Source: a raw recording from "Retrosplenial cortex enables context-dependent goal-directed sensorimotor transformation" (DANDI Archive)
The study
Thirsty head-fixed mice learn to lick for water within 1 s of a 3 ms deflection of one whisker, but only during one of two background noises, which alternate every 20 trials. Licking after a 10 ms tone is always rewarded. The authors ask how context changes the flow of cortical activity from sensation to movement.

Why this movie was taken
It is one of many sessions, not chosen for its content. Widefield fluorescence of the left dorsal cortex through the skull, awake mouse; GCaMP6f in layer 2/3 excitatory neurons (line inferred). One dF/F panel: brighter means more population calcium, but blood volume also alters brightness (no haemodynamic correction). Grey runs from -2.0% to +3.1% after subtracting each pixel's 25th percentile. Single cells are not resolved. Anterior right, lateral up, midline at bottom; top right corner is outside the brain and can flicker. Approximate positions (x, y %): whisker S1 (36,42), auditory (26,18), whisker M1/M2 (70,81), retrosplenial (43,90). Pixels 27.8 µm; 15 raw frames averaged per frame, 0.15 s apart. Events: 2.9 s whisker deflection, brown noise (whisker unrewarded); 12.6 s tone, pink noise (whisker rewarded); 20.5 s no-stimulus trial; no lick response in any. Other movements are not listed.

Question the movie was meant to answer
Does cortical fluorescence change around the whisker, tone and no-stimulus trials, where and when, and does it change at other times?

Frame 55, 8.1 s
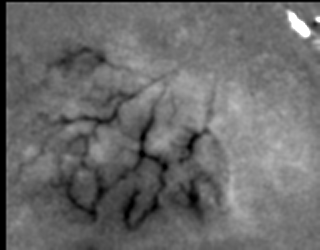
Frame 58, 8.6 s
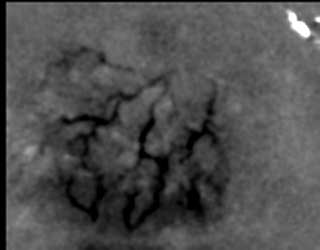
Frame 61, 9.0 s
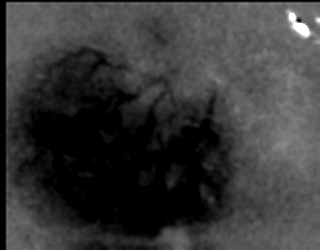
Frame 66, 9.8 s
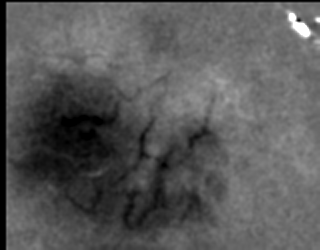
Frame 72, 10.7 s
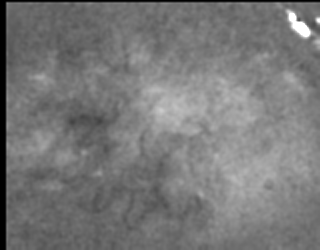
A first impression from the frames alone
Fast diffuse darkening of a whole territory with a sharp curved border, mostly reversed within about 0.8 s. Seen: after the branching vessels darken, the tissue between them falls to the display floor by 9.0 s, with one step of almost 0.8% in posterior cortex. Frontal cortex across a curved border barely changes. A faint edge lies along much the same line at 8.1-8.6 s and again at 9.8-10.2 s. Inference: capillary and venous filling within one vascular territory is the likeliest cause. The last step is fast for arterial dilation alone, and the edge ripples that marked earlier movement are absent. A venous pressure surge after exertion, or a change in brain height, could add. It should not be read as neuronal silence.

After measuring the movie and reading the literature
Brief blood shadow that mostly spares frontal cortex
In one recording the back and middle of a mouse's cortex darken for about two seconds while the front hardly changes, most likely because extra blood absorbs the light, since one mouse with a calcium-insensitive marker shows darkening of similar size and speed in a smaller area.

What cannot be tested comes first: there is no blood-sensitive channel, body video, vessel map or unclipped raw data. The darkening is seen; its cause is inferred.

In one event, posterior, medial and whisker-somatosensory cortex darken while frontal cortex changes little. Tissue falls from +1.7% at 7.2 s to -1.7% at 9.0 s, and surface vessels lead it. Against the preceding quiet frames the territory loses 2.0% and frontal cortex 0.5%. A reference spot changes by 0.4%, so lamp and focus are unlikely.

Three parts of the original description do not hold as written. Across the whole area the final steps are smaller than two earlier falls of the same event and than many ordinary steps, though large local steps are denser here. The border is stationary for most of a second but mostly graded over 0.3-1.4 mm. Recovery is 44% at 9.75 s and complete only at 10.65 s. Clipping makes these bounds, and could exaggerate how uniform and sharp the darkness looks; subtracting a constant per pixel could not create it.

All five other movies have posterior troughs (21). Frontal sparing is common rather than general: picking troughs from the frontal trace, posterior was deeper in 15 of 23, including 4 of 4 in GFP and only 1 of 3 in the main movie. The border is crossed by an event in the same mouse.

The strongest evidence for blood is one GFP mouse, whose marker does not report calcium. In a region chosen from a different event it falls 0.67% and 0.56% in successive frames and rises 0.59% in one, and its tissue pixels are unclipped. So speed does not require neuronal silence or a pressure surge. Against a simple match, GFP vessels and tissue fall together, the dark area is smaller and more medial, and the far posterior patch is absent. A calcium part in that patch is therefore quite possible.

A movement trigger is weaker than it looks. Image ripple preceded 21 of 22 troughs, but chance alone gives 43-97%; ripple energy was only 3-15% above shifted values, not significant in GFP.

The source paper does not discuss this in the passages found. The nearest known result opened is a blood-volume rise in limb cortex without one in frontal cortex during locomotion (PMC6893036); GFP occlusion of similar size to sensor signals is also published (PMC12119086). What remains is a caution: uncorrected single trials here can carry a regional shadow of about 2% that could pass for inactivity.

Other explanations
1. Calcium adds to the fast posterior step (about 0.5 that it adds measurably; about 0.1 that it dominates). For: 73-83% of f58-61 step variance lies in six spatial modes of the rest of the movie (held-out median 65%, range 28-84%); a posterior dark patch recurs at f175-178 without obvious dark vessels; the GFP mouse lacks the far posterior patch. Against: comparable GFP speed.
2. Venous pressure surge or brain-height change (about 0.05 as main cause; untested). For: intracranial pressure rises with behaviour (PMC8802326). Against: ripple measure is flat during f58-61; early change reported in draining veins is a haemoglobin decrease (PMC11931294).
3. Lamp, focus, shadow or frame error (under 0.02): reference blob and frontal cortex change little, and dark pixels follow vessels.
4. One vascular territory sets the border (about 0.25; no vessel map to test it). For: stationary during f59-64. Against: crossed in the same mouse at f166-168.

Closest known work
PMC6893036 (opened, passages), nearest: 530 nm reflectance in head-fixed mice; during locomotion blood volume rises in forelimb/hindlimb cortex with no change or slight reflectance increase in frontal cortex. Same: regional absorption change sparing frontal cortex. Differs: measured locomotion and reflectance, averaged, not one GCaMP event.
PMC12119086 (opened, passages): GFP signals from haemodynamic occlusion, including widefield, comparable to sensor signals and spatially heterogeneous. Same mechanism; differs: locomotion onset gave an average GFP increase in V1.
PMC11931294 (opened, passages): early haemoglobin decrease in draining veins at locomotion, then rise in barrel-region vessels; opposite initial sign.
PMC8802326 (opened, passages): review with regional locomotion blood-volume maps.
Huo, Smith and Drew 2014 was not opened; seen only in reference lists.
Left as new: only the single-event shape and a border within one mouse, not shown to be reproducible.

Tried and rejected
Unusual step speed: rejected as a whole-area claim by ranking against other steps and by GFP. Universal frontal sparing: reduced to 15 of 23 by frontal-triggered detection. Ripple before trough as proof of movement: near chance by presence, small excess by energy. Fixed border: not upheld across two sessions registered within 0.75 px. Vessel-first order in GFP: not clear. Poor map matches: RD045 f31-33 r 0.23, RD052 r 0.41, RD042 f75-77 r 0.53, RD057 f181-183 r 0.60; quiet controls 0.20, -0.32, -0.52.
Processing: subtracting each pixel's 25th percentile adds a constant per pixel, so it cannot create a change in time. The display range clips the trough and can make it look more uniform and its edge sharper. Averaging 15 raw frames limits timing to 0.15 s; smoothing is 0.8 px, far below the border width. The 30 s excerpt cannot give frequency. No motion correction: ripples can mimic fine dark lines. A black frame 101 in the GFP movie was excluded or interpolated.

